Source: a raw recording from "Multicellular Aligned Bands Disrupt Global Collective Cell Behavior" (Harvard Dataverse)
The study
The authors confine primary pig aortic valve interstitial cells to microcontact-printed circular collagen islands, nominally 400 µm across, on polyacrylamide gels of about 20 kPa, and study how the cells behave collectively. Other experiments in the archive include daily imaging of untreated islands and calcium depletion with EDTA.

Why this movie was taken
It is one of several time-lapses of untreated islands, made to follow cells within an island over about a day. The file is unlabelled; cell type is inferred from the paper. Grey is phase contrast. Red is the authors' overlay, inferred to be propidium iodide (dead-cell nuclei), reportedly applied at the start; its brightness is uncalibrated and changes across the whole experiment, so fading does not show recovery or clearance. There are 50 frames; 30 min per frame (about 24.5 h in all) and about 1 µm per pixel are inferred, not recorded. Culture age at the start is unknown and no stimulus is recorded. The crop follows the island; black margins lie outside the camera field and may hide part of it. Grey was divided by each frame's median; abrupt whole-frame focus or shading changes are artefacts.

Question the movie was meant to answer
How do the cells on a confined circular island move, arrange themselves, divide or die over about a day, and does this differ between parts of the island?

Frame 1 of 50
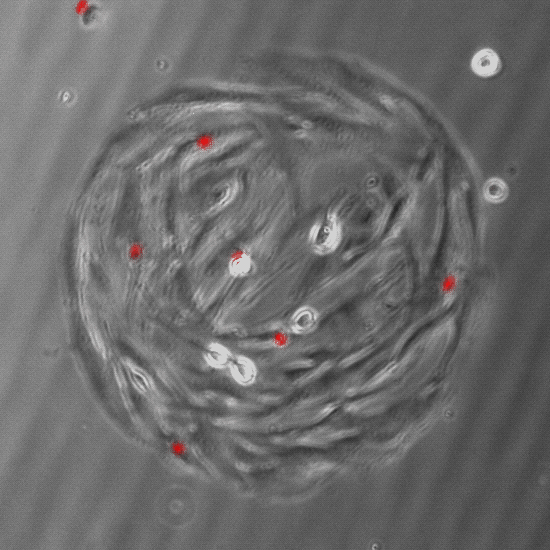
Valve interstitial cells are the fibroblast-like cells that maintain aortic valve matrix. They grip collagen through integrins and pull on it with actomyosin, and cadherin junctions pass that tension between neighbours. Here they can attach only to a collagen disc on a gel of about 20 kPa, stiff enough in other studies to favour myofibroblast-like, contractile cells. Since the cells cannot spread past the collagen edge, the movie tests whether confinement makes movement, alignment, division and death differ between rim and centre.

The island already holds a crowded, apparently continuous sheet. Cells at the rim lie stretched along the boundary, and those in the lower part form curved, roughly concentric bands. Many central cells instead run in parallel diagonally across the disc, so the circular order is incomplete there.

Two bright rounded cells touching in the lower interior are probably daughters finishing division. Other single rounded cells could be in mitosis or detaching; one has propidium iodide signal at its edge, which favours death. About six propidium iodide-positive spots, probably nuclei of cells with failed membranes, are scattered from near the rim to the interior, too few to show a regional pattern. Rounded cells or debris outside have not spread, consistent with the surrounding gel being non-adhesive.

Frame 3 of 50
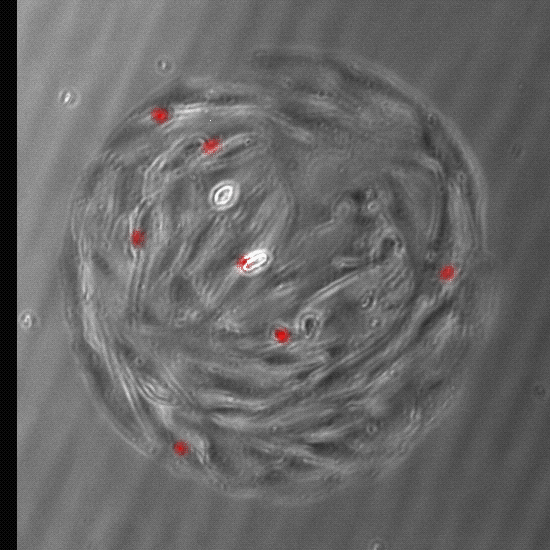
Cells in the crowded interior are still cycling. The touching pair lost its bright, rounded form within about 30 min and no propidium iodide appeared in its place, as expected if live daughters re-adhered and flattened, though neither can be followed in the sheet. Left of centre, a spindle-like cell has rounded up over the hour without staining, probably entering mitosis as it loosens its adhesions and stiffens its cortex.

The stained bright cell near the centre has elongated and now shows a slit-like interior while the stained spot stays at its edge. That weakens my earlier reading of death: it may be a dividing cell beside a dead nucleus.

A new propidium iodide-positive spot sits at the upper-left rim, from fresh membrane failure or a drifting dead cell that settled there. The other spots shift only slightly, left and right ones the same way, so these dead nuclei show no rotation. The live cells along the very edge nevertheless edged counterclockwise by several micrometres, a first hint that rim cells crawl along the boundary. Bright cells outside have disappeared, consistent with weak attachment there.

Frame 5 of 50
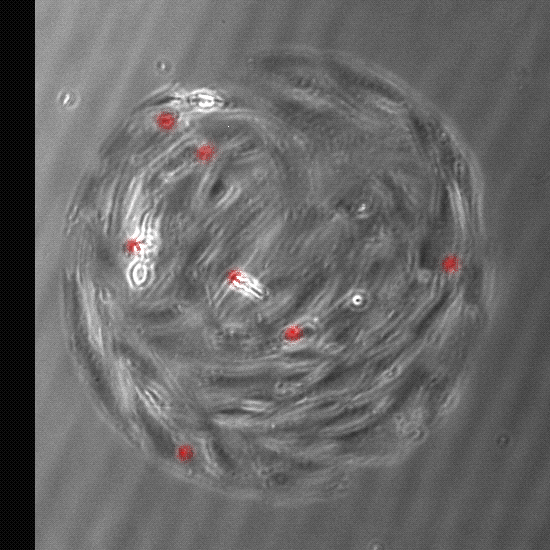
The dead-cell markers now join the rim in suggesting that the sheet is turning counterclockwise. Over the hour the stained nuclei moved down on the left, rightward below centre and up on the right, by roughly 7-15 µm, while debris on the surrounding gel stayed put and the outermost cells kept edging the same way. The spot at the upper-left rim does not fit, and dead nuclei are only passive tracers. Confined sheets of other cell types can rotate this way, possibly started by edge-guided border cells that pass their direction inward through cell contacts [PMC9943890].

The left-of-centre rounded cell flattened within 30 min without staining, as expected after mitosis, though two daughters are not resolved. At the upper-left rim another cell rounded, then elongated along the boundary; it may be dividing or re-spreading. A further rounded cell appears beside the left stained nucleus.

The bright central cell has pivoted around its stained end and stayed refractile for about 2 h. That is long for mitosis, so a poorly attached, dying cell becomes more likely again. No new propidium iodide-positive nucleus appears.

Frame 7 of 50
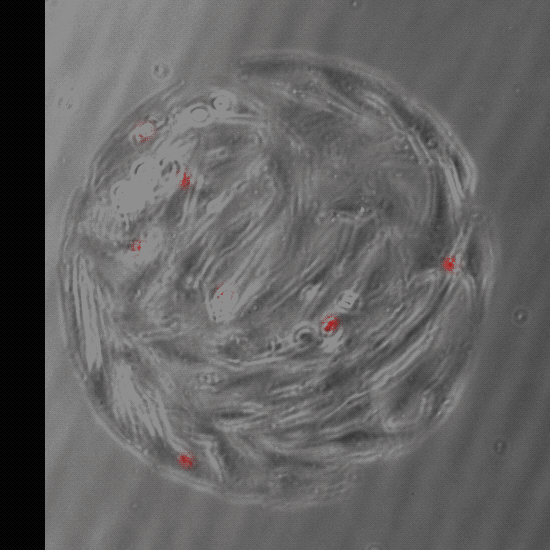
The sheet keeps turning counterclockwise, but it shears rather than rotating as a rigid disc. Measured against debris on the gel, the stained nucleus below centre travelled rightward by about 40 µm in the hour and the upper-left interior one moved down and left by about 27 µm, while those near the right and lower rim barely moved. The upper-left rim nucleus, the earlier exception, now moves with the turn. The left one does not, and a small bright cell right of the fast nucleus stayed nearly in place, so neighbours are sliding past one another. Rim cells may hold firmer adhesions, or dead nuclei may ride on individual cells.

At the upper-left rim, one rounded cell was followed within 30 min by two touching rounded profiles lined up along the edge, probably a division, though a neighbour rounding up is possible. Nearby, the upper-left interior holds a cluster of raised, rounded cells, dividing or loosening. No new propidium iodide-positive nucleus appears; the weaker stain here coincides with clipped whole-frame contrast.

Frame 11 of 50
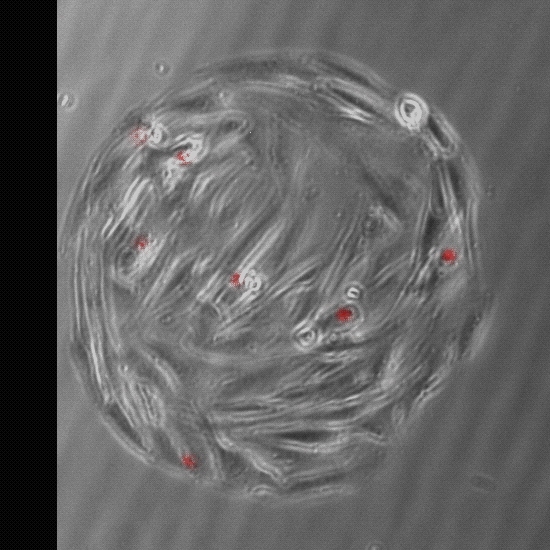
The turn is no longer uniform: cells at the edge keep creeping counterclockwise, while parts of the interior have started to go their own way. Over two hours the outermost cells advanced on average by about 10-15 µm and the right-rim stained nucleus edged the same way. The stained nucleus below centre also moved only about 15 µm counterclockwise, while the upper-left interior one climbed steadily by about 22 µm, against the turn. The central one moved up and right along its elongated neighbours, so local crawling along aligned cells, or pushing between them, now competes with rotation.

The raised upper-left interior cells have mostly become spindle-shaped, so they were probably rounded temporarily rather than dying. At the nearby rim, the presumed daughters moved apart yet stayed round, one for about 1.5 h, so my division reading is weaker; separately loosened cells fit too. A bright cell inside the lower-right rim rounded and flattened again within an hour, a better mitosis candidate. Another has just rounded at the upper-right rim, unstained.

The central cell, crumpled and refractile for hours beside its stained spot, looks increasingly dead. No new propidium iodide-positive nucleus appears.

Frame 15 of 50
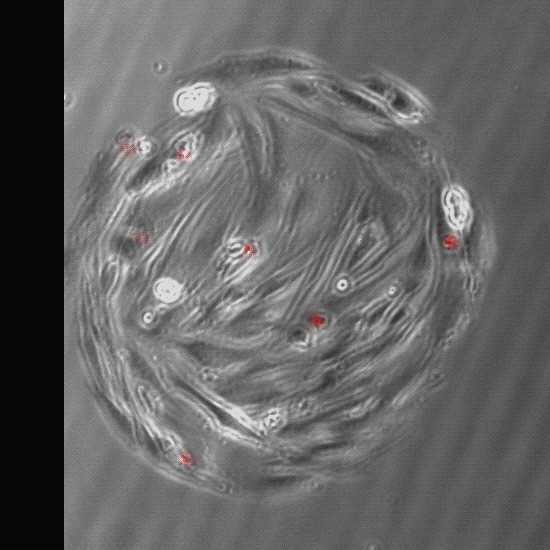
Rounding is now frequent, and most of it looks mitotic. The unstained cell at the upper-right rim became two touching rounded profiles within 30 min and flattened along the boundary in the next 30, the clearest division so far. Others rounded briefly in the lower interior and at the right rim. Two-lobed bright bodies now sit at the upper-left and right rims, and a single rounded cell sits left of centre, so rounding is not confined to the rim. In the centre a large cell rounded within 30 min, still tethered by a long process, then became ragged over the next hour; it could be dividing or dying.

The rim and interior now diverge. The stained nucleus below centre reversed and drifted leftward by about 25 µm, while those at the right and upper-left rim edged counterclockwise by 10-20 µm along with the outermost cells, so the interior there probably shears against the rim. The central stained nucleus separated from its crumpled neighbour, supporting two cells, then jumped about 40 µm in 30 min to lie beside the ragged central cell. It was probably dragged, although a new membrane failure there while the old spot faded cannot be excluded. Notches at the upper-left and upper-right rim suggest contractile neighbours pulling inward where rim adhesion loosened.

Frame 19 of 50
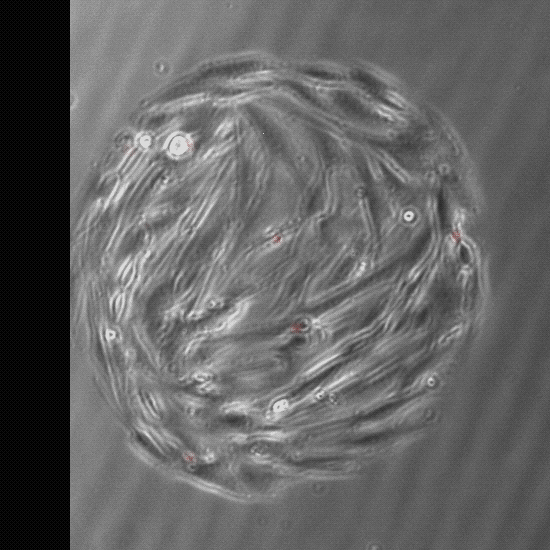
Proliferation continues, and daughters re-spread quickly along the boundary. At the upper-left rim, the two-lobed body separated into two profiles lined up with the edge within an hour, then flattened. A left-rim cell rounded, became a touching pair 30 min later and flattened in the next 30, another probable division. In the lower interior, a long spindle cell apparently retracted into a large sphere, stayed round for about an hour, then became two-lobed and flattened. Most candidates lie in the outer island, but they are too few to establish a regional bias.

The notch beside the upper-left pair filled as its cells spread, so mitotic rounding probably explains it better than pulling by neighbours.

The central stained nucleus crept up and right along aligned cells while the one below it kept drifting left, opposite to the slight counterclockwise creep at the right rim; the interior is still shearing. A rounded cell beside the upper-left stained nucleus could be mitotic or detaching. No new propidium iodide-positive nucleus appears, although the globally dim stain could hide one.

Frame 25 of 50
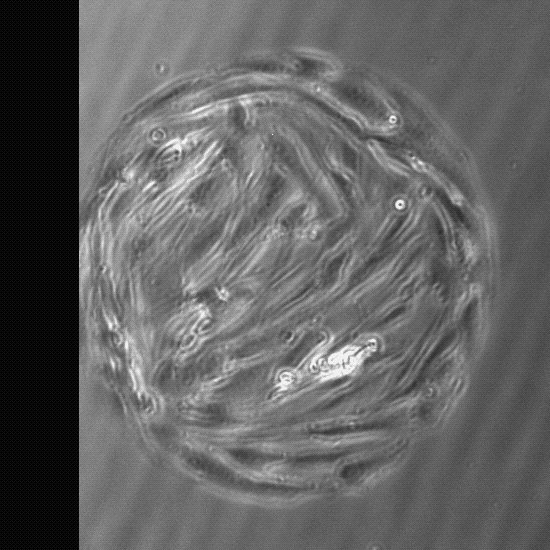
Division is now plain in the interior as well as at the rim, so the earlier hint of an outer bias weakens. Two cells at the upper right, one inside and one at the boundary, rounded within the same 30 min. The rim cell became two-lobed in the next 30 min and then flattened; the interior one elongated into paired profiles about 30 min later. The large upper-left sphere also flattened, favouring mitosis over detachment. Left of centre, another two-lobed body appeared and re-spread within 30 min.

A rounded lower-interior cell has just stretched along its neighbours' axis, probably in cytokinesis, though its granular outline could be death-associated blebbing. A compact bright body near it persisted for 3 h and may be poorly attached or dead.

Spindle cells have filled the lower-right rim in bands along the edge, while central cells remain diagonal. The outermost cells still edge counterclockwise while the interior drifts slightly clockwise, so the two keep shearing. A small rounded body inside the right rim was carried about 25 µm counterclockwise as the rim cell rounded, then slid back, so mitotic rounding moves its neighbours only briefly. Propidium iodide is no longer visible anywhere, so new deaths cannot be judged.

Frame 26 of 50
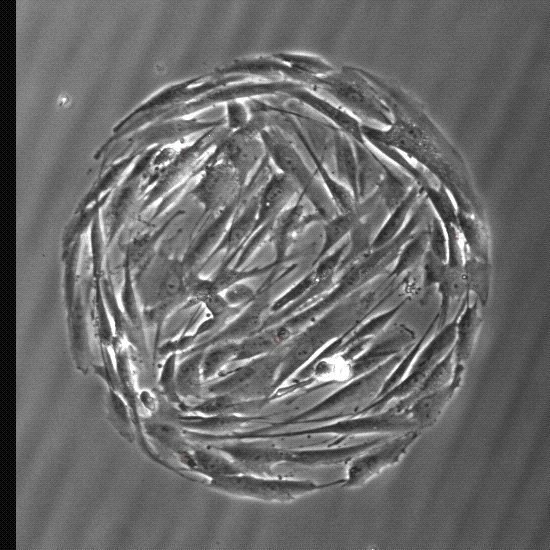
The island's basic layout probably did not change in these 30 min. The sharper cell outlines come with a whole-frame refocus, so they reveal existing organisation rather than sudden spreading. Valve interstitial cells form a mesh of individual, often crossing spindles with paler areas between them. Some of these areas hold visible nuclei, so thin, flat cells cover at least part of them, and my first impression of a continuous sheet needs qualifying. Rim cells follow the boundary in overlapping strands and central cells run diagonally, probably guided by the adhesive edge and by neighbours respectively.

The stretched lower-interior cell is now a compact bright body beside a dark, rounded one. They could be daughters, but re-spreading is not evident and death remains possible. A granular cluster in the right interior resembles cell fragments, but refocusing may simply have exposed it.

Propidium iodide reappears faintly below centre and at the lower-left rim. Its absence in frame 25 was therefore probably defocus, and these spots need not be new deaths.

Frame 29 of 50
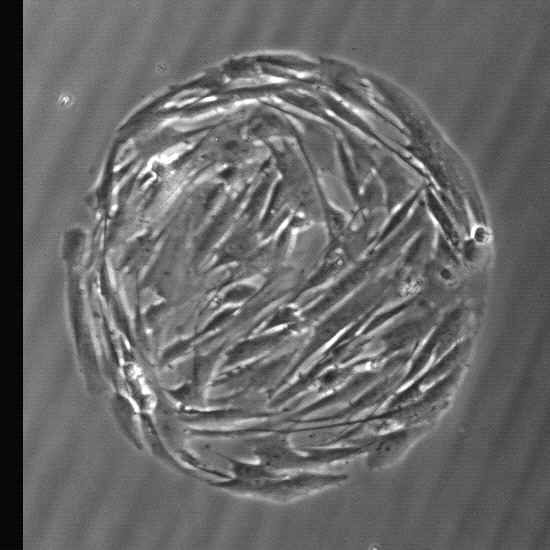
The valve interstitial cells are still dividing, and one upper-left interior cell shows the full mitotic shape cycle. This broad, granular, flattened cell drew in its edges within 30 min, became a sphere by the next and had flattened after another, without staining. Actomyosin probably stiffened its cortex as its adhesions weakened. Two small dark bodies now lie there, possibly daughters, though their boundaries are unclear.

The bright lower-interior body also dimmed and flattened into spindle-like profiles without staining, so division or re-adhesion now seems likelier than death. At the right rim a cell rounded at the very boundary, then shifted about 20 µm counterclockwise; a dark rounded neighbour suggests division, but loosening is possible.

The stained nucleus below centre moved about 12 µm up and right along aligned spindles, against its earlier leftward drift, while the lower-left one barely moved, so its motion remains local. Faint upper-left propidium iodide is probably the earlier nucleus reappearing, not a new death. Left-centre outlines softened with focus, so gap closure there is uncertain.

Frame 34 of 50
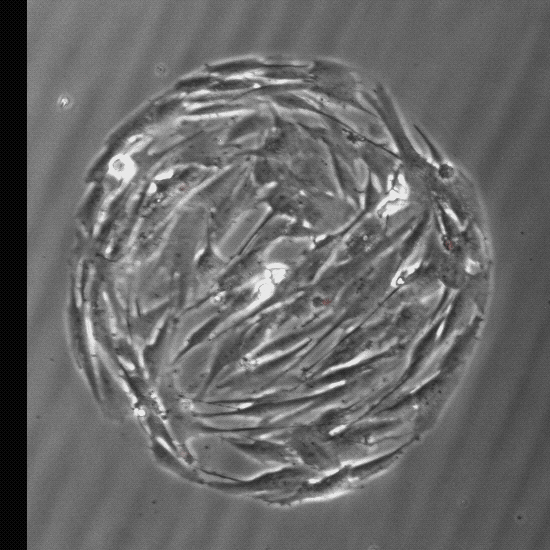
Rim movement is strongly coherent again. Measured against gel debris, a left-rim cell slid downward by at least 40 µm, a lower-rim spindle advanced rightward and the gap ahead of it closed, and the outermost cells as a whole crept counterclockwise at about 7 µm/h. The right-rim rounded body crept about 75 µm counterclockwise in 2 h, then stalled. The lower-left stained nucleus barely moved, so this is not rigid rotation. That rounded body has never flattened, so I withdraw division there; it is probably a loosened cell being carried.

At the upper right, cells withdrew about 40 µm from the boundary, leaving a notch under a converging fan of spindles; contractile tension probably outpulled rim adhesions. The stained nucleus below centre jumped up and right as an adjacent cell rounded, then slowed and edged back, suggesting neighbours drag it.

Proliferation continues. An upper-right interior sphere became irregular and lobed within 30 min, and a central bright pair appeared equally fast, both probable divisions. An upper-left cell has just rounded, unstained. Right-rim propidium iodide is probably the earlier nucleus reappearing.

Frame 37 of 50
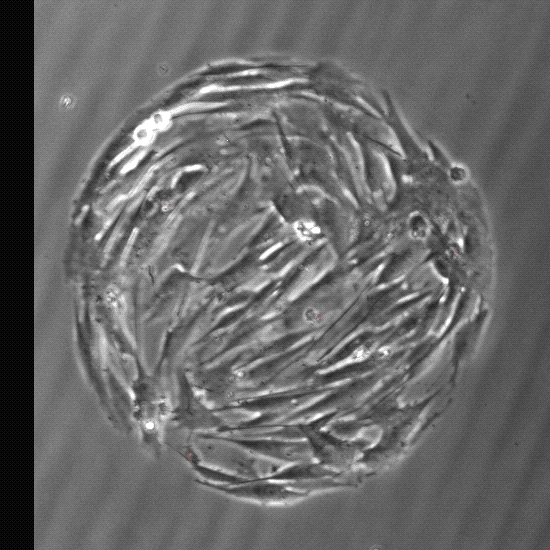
Division and rim tearing now overlap. The central pair and the upper-right sphere both flattened into spindles within 30 min, strengthening the division reading. The rounded upper-left cell turned granular and lobed in 30 min, then shrank into the spindles, so division is likely though its daughters are not resolved. Farther along that rim, two touching rounded cells have just appeared where spindles lay, probably new daughters.

At the lower left, rim cells abruptly pulled back into a cluster about an hour ago, leaving a gap crossed by a thin strand. Contractile tension probably outpulled adhesion there, as at the upper-right notch, which persists.

The stained nucleus below centre slid back about 17 µm in the first 30 min, mostly leftward, then crept partly back and downward, keeping close to a small round body that is probably the same dead cell. The upper-left stained nucleus meanwhile moved over 15 µm down and left, so neighbours are dragged in different ways, which suggests local sliding rather than rotation. Above centre, a ragged cell compacted into an unstained, blebbed body: dying or dividing.

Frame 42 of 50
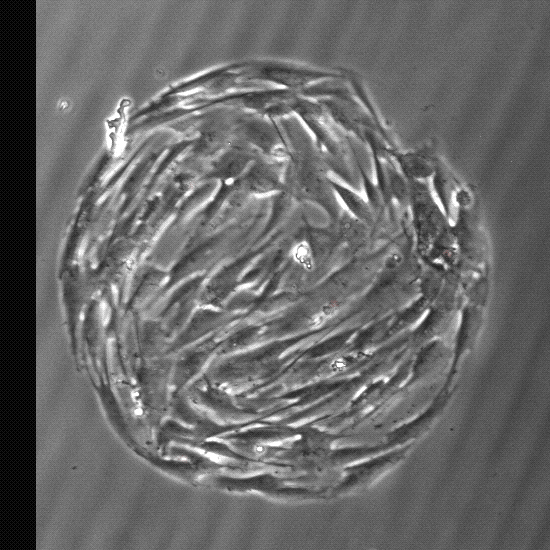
Rim tearing is repairable: over about 1.5 h, cells at the lower left spread along the edge and replaced the gap with overlapping spindles. The upper-right notch instead persists as a nearly straight edge, probably held taut by contractile spindles spanning it.

Proliferation stays frequent. The upper-left rim pair flattened within 30 min while another touching pair appeared farther inside and flattened equally fast. A sphere in the lower interior also vanished within 30 min, then two irregular bright cells appeared to its left and above it and re-spread within 30-60 min. These are probably divisions, though daughters are rarely resolved.

Another upper-left rim cell rounded, then became a ragged, refractile body projecting over the non-adhesive gel. It could be a failing attachment or a division pushed outward; it is unstained. The blebbed body above centre has not re-spread in 2.5 h, favouring death.

Rim cells and their inner neighbours now slide past each other. The outermost cells keep edging counterclockwise, but those just inside have turned clockwise, each at about 5 µm/h, and the right-rim rounded body went clockwise in the last hour. The stained nucleus below centre again moved up and right along its neighbours.

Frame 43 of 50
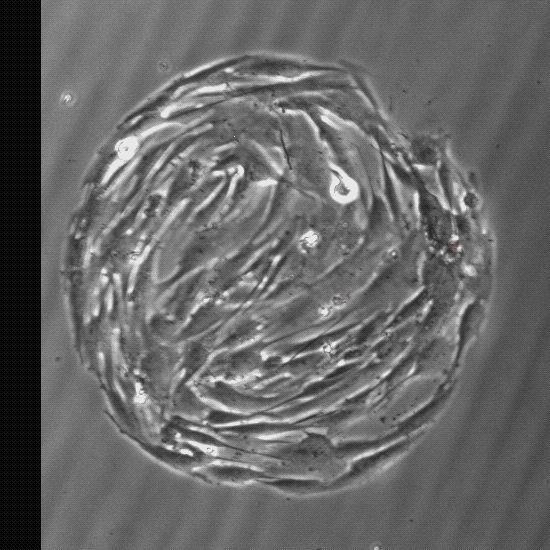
The island's cells are still rounding up without losing membrane integrity. In the upper-right interior, a spindle has drawn into a large sphere within 30 min and keeps a thin tail along its former axis. It is unstained, so mitotic entry is likely, with the tail probably marking an adhesion not yet released.

The ragged body projecting from the upper-left rim is gone. A smooth, unstained rounded cell now lies close to its former base, about 25 µm from its centre and just inside that rim, trailing a process along the edge. The ragged cell was probably pulled back by its remaining attachments, which weakens my failing-attachment reading, but it could instead have detached while a neighbour rounded.

The body above centre is more compact but still has not re-spread after about 3 h, further favouring death. Measured against gel debris, the stained nucleus below centre slid about 10 µm rightward and the right-rim rounded body about 10 µm clockwise, while the right-rim stained nucleus barely moved: local sliding again. The upper-right notch persists.

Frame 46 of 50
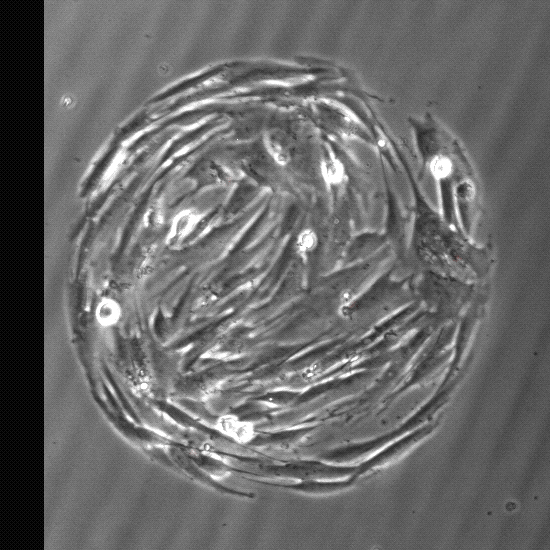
Tension now seems to be parting the sheet at the upper right. The persistent notch has deepened into a cleft between taut spindles and a small group of right-rim cells, and their contacts or adhesions to collagen probably failed. One cell there rounded within 30 min, became two-lobed in the next and is now a smaller sphere; division or loosening both fit. The right-rim rounded body moved about 15 µm counterclockwise, while the nearby stained nucleus moved slightly the other way, so even neighbours diverge. Elsewhere the cells just inside the edge again slid clockwise beneath a nearly still outer rim.

Rounding remains widespread. The upper-right interior sphere lost its tail, stayed round for about an hour, then became irregular, probably dividing. A left-rim cell rounded about 30 min ago and was carried about 15 µm clockwise, a lower-interior pair has just appeared, and the upper-left rim cell flattened within 30 min.

The body above centre is now smooth and unstained, with a trailing process after about 4.5 h. That weakens my death reading: it may be alive but poorly attached.

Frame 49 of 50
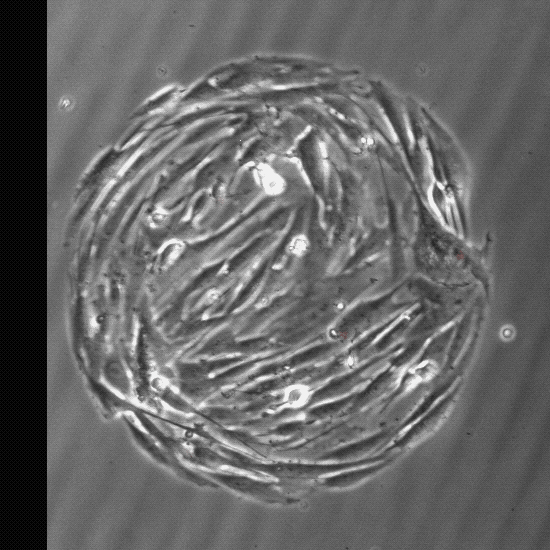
The upper-right cleft turned out to be repairable. Over about 1.5 h the right-rim cells elongated along the boundary and spread back toward their upper neighbours, leaving only a narrow gap, so my reading of a parting sheet was premature. The rounded cell beside the cleft flattened within 30 min, and its re-spreading probably helped the closure. Renewed adhesion to the exposed collagen would explain it.

Rounding keeps cycling in most regions. The lower-interior pair flattened within 30 min, and the upper-right interior sphere re-spread too. An upper-left interior cell rounded, then elongated, and two small profiles now lie there, probably daughters. The left-rim sphere stayed round for about 1.5 h before flattening. New bright cells have appeared in the upper and lower interior, all unstained.

The body above centre is granular again and lacks its tail after about 6 h, so death regains ground without propidium iodide confirming it. The stained nucleus below centre slid 25-30 µm downward, almost all in the last hour, while the right-rim one barely moved: motion of the dead cells remains local.

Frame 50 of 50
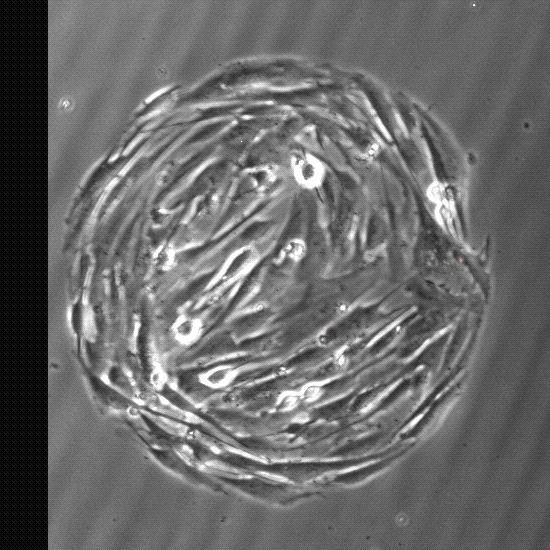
Cell rounding and probable division continue to the end. In the lower interior, a rounded cell gave way within 30 min to two smaller bright profiles lined up with neighbouring spindles, a probable daughter pair. In the upper interior, the bright cell was replaced by an irregular, spreading profile, while a sphere about 35 µm away stands where an elongated cell lay, with a thin tail suggesting it retracted. Another sphere left of centre and a teardrop-shaped cell in the lower interior are also unstained, so mitotic entry is likely. Two touching rounded profiles beside the right-rim cleft may be daughters or loosening cells; the cleft remains nearly closed.

The body above centre stays lobed and has not re-spread, still favouring death. Two interior stained nuclei shifted leftward by 10-15 µm, one of them also downward, while the right-rim one stayed put. Over the day, then, the island never turned as one disc: its outermost cells crept counterclockwise on and off throughout, while the interior slid locally and the zone just inside the rim eventually reversed. Rim repair and widespread probable division accompanied this, but the fading propidium iodide signal leaves regional death unresolved.

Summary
Valve interstitial cells grip a collagen disc and transmit actomyosin tension through one another. The adhesive edge probably aligns rim cells circumferentially, while interior cells align with neighbours. That layout, a ring around a diagonal core, was present at 0 h and remained at 24.5 h. The outermost cells crept counterclockwise for most of the day, at about 6-8 µm/h during the first 6 h and mostly 3-6 µm/h later, with pauses. From about 1 to 3 h interior stained nuclei joined a shearing counterclockwise turn; by 5 h some opposed it, and interior motion became mostly local sliding. From about 18 to 22.5 h cells just inside the rim moved clockwise, against the edge. Cells repeatedly rounded and re-flattened, often within 30-60 min and sometimes as pairs, so division probably continued throughout. The rim also opened. An upper-right notch appeared by 16.5 h, deepened into a cleft by 22.5 h and nearly closed by 24 h. A lower-left gap opened at about 17 h and had filled by 20.5 h. Contractile pulling followed by re-spreading is the likely explanation. Refocusing near 12.5 h revealed individual spindles rather than a new structure.

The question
The movie answers this partly. Regional arrangement is clear: rim cells follow the edge and central cells run diagonally (frames 1, 26, 42, 50). Movement differed by region: the rim crept one way in most periods, while the interior turned early (frames 3-7) and then slid locally and reversibly (frames 11-50). Dead nuclei alone hid the rim creep, because those lodged near the lower-left rim barely moved. Probable divisions occurred at the rim (frames 11-15) and in the interior (frames 19-25, 34-37, 49-50), with no demonstrable regional bias because daughters were rarely resolved and events were not counted systematically. Regional death is not answered: about six stained nuclei were scattered at the start, and propidium iodide faded later.

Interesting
1. The edge kept one handedness while cells about 30 µm further in reversed. Two other untreated islands (6-2 and 12-1) also crept counterclockwise at the edge, one from about 4 h and the other only from about 12 h, so the direction may reflect cell chirality. Confidence is moderate that the edge drifts and low for chirality, from three islands. Tracking labelled nuclei in many islands, with and without low-dose actin drugs, would test it.

2. Both late openings, upper right and lower left, lay roughly where the diagonal core meets the circumferential rim. Such misalignment, or shear between counter-moving zones, may concentrate tension. Confidence is low, from two sites on one island. Orientation mapping with traction-force microscopy across many islands, plus local laser cuts or blebbistatin, would test it.

3. The refractile body above centre stayed unspread for over 6 h without visible propidium iodide, and briefly had a trailing process. It may be dying with its membrane intact, a stalled mitosis or a poorly attached live cell. Confidence is high that it failed to spread and low for the cause. Fresh propidium iodide with a caspase-3/7 reporter and nuclear label would distinguish these.

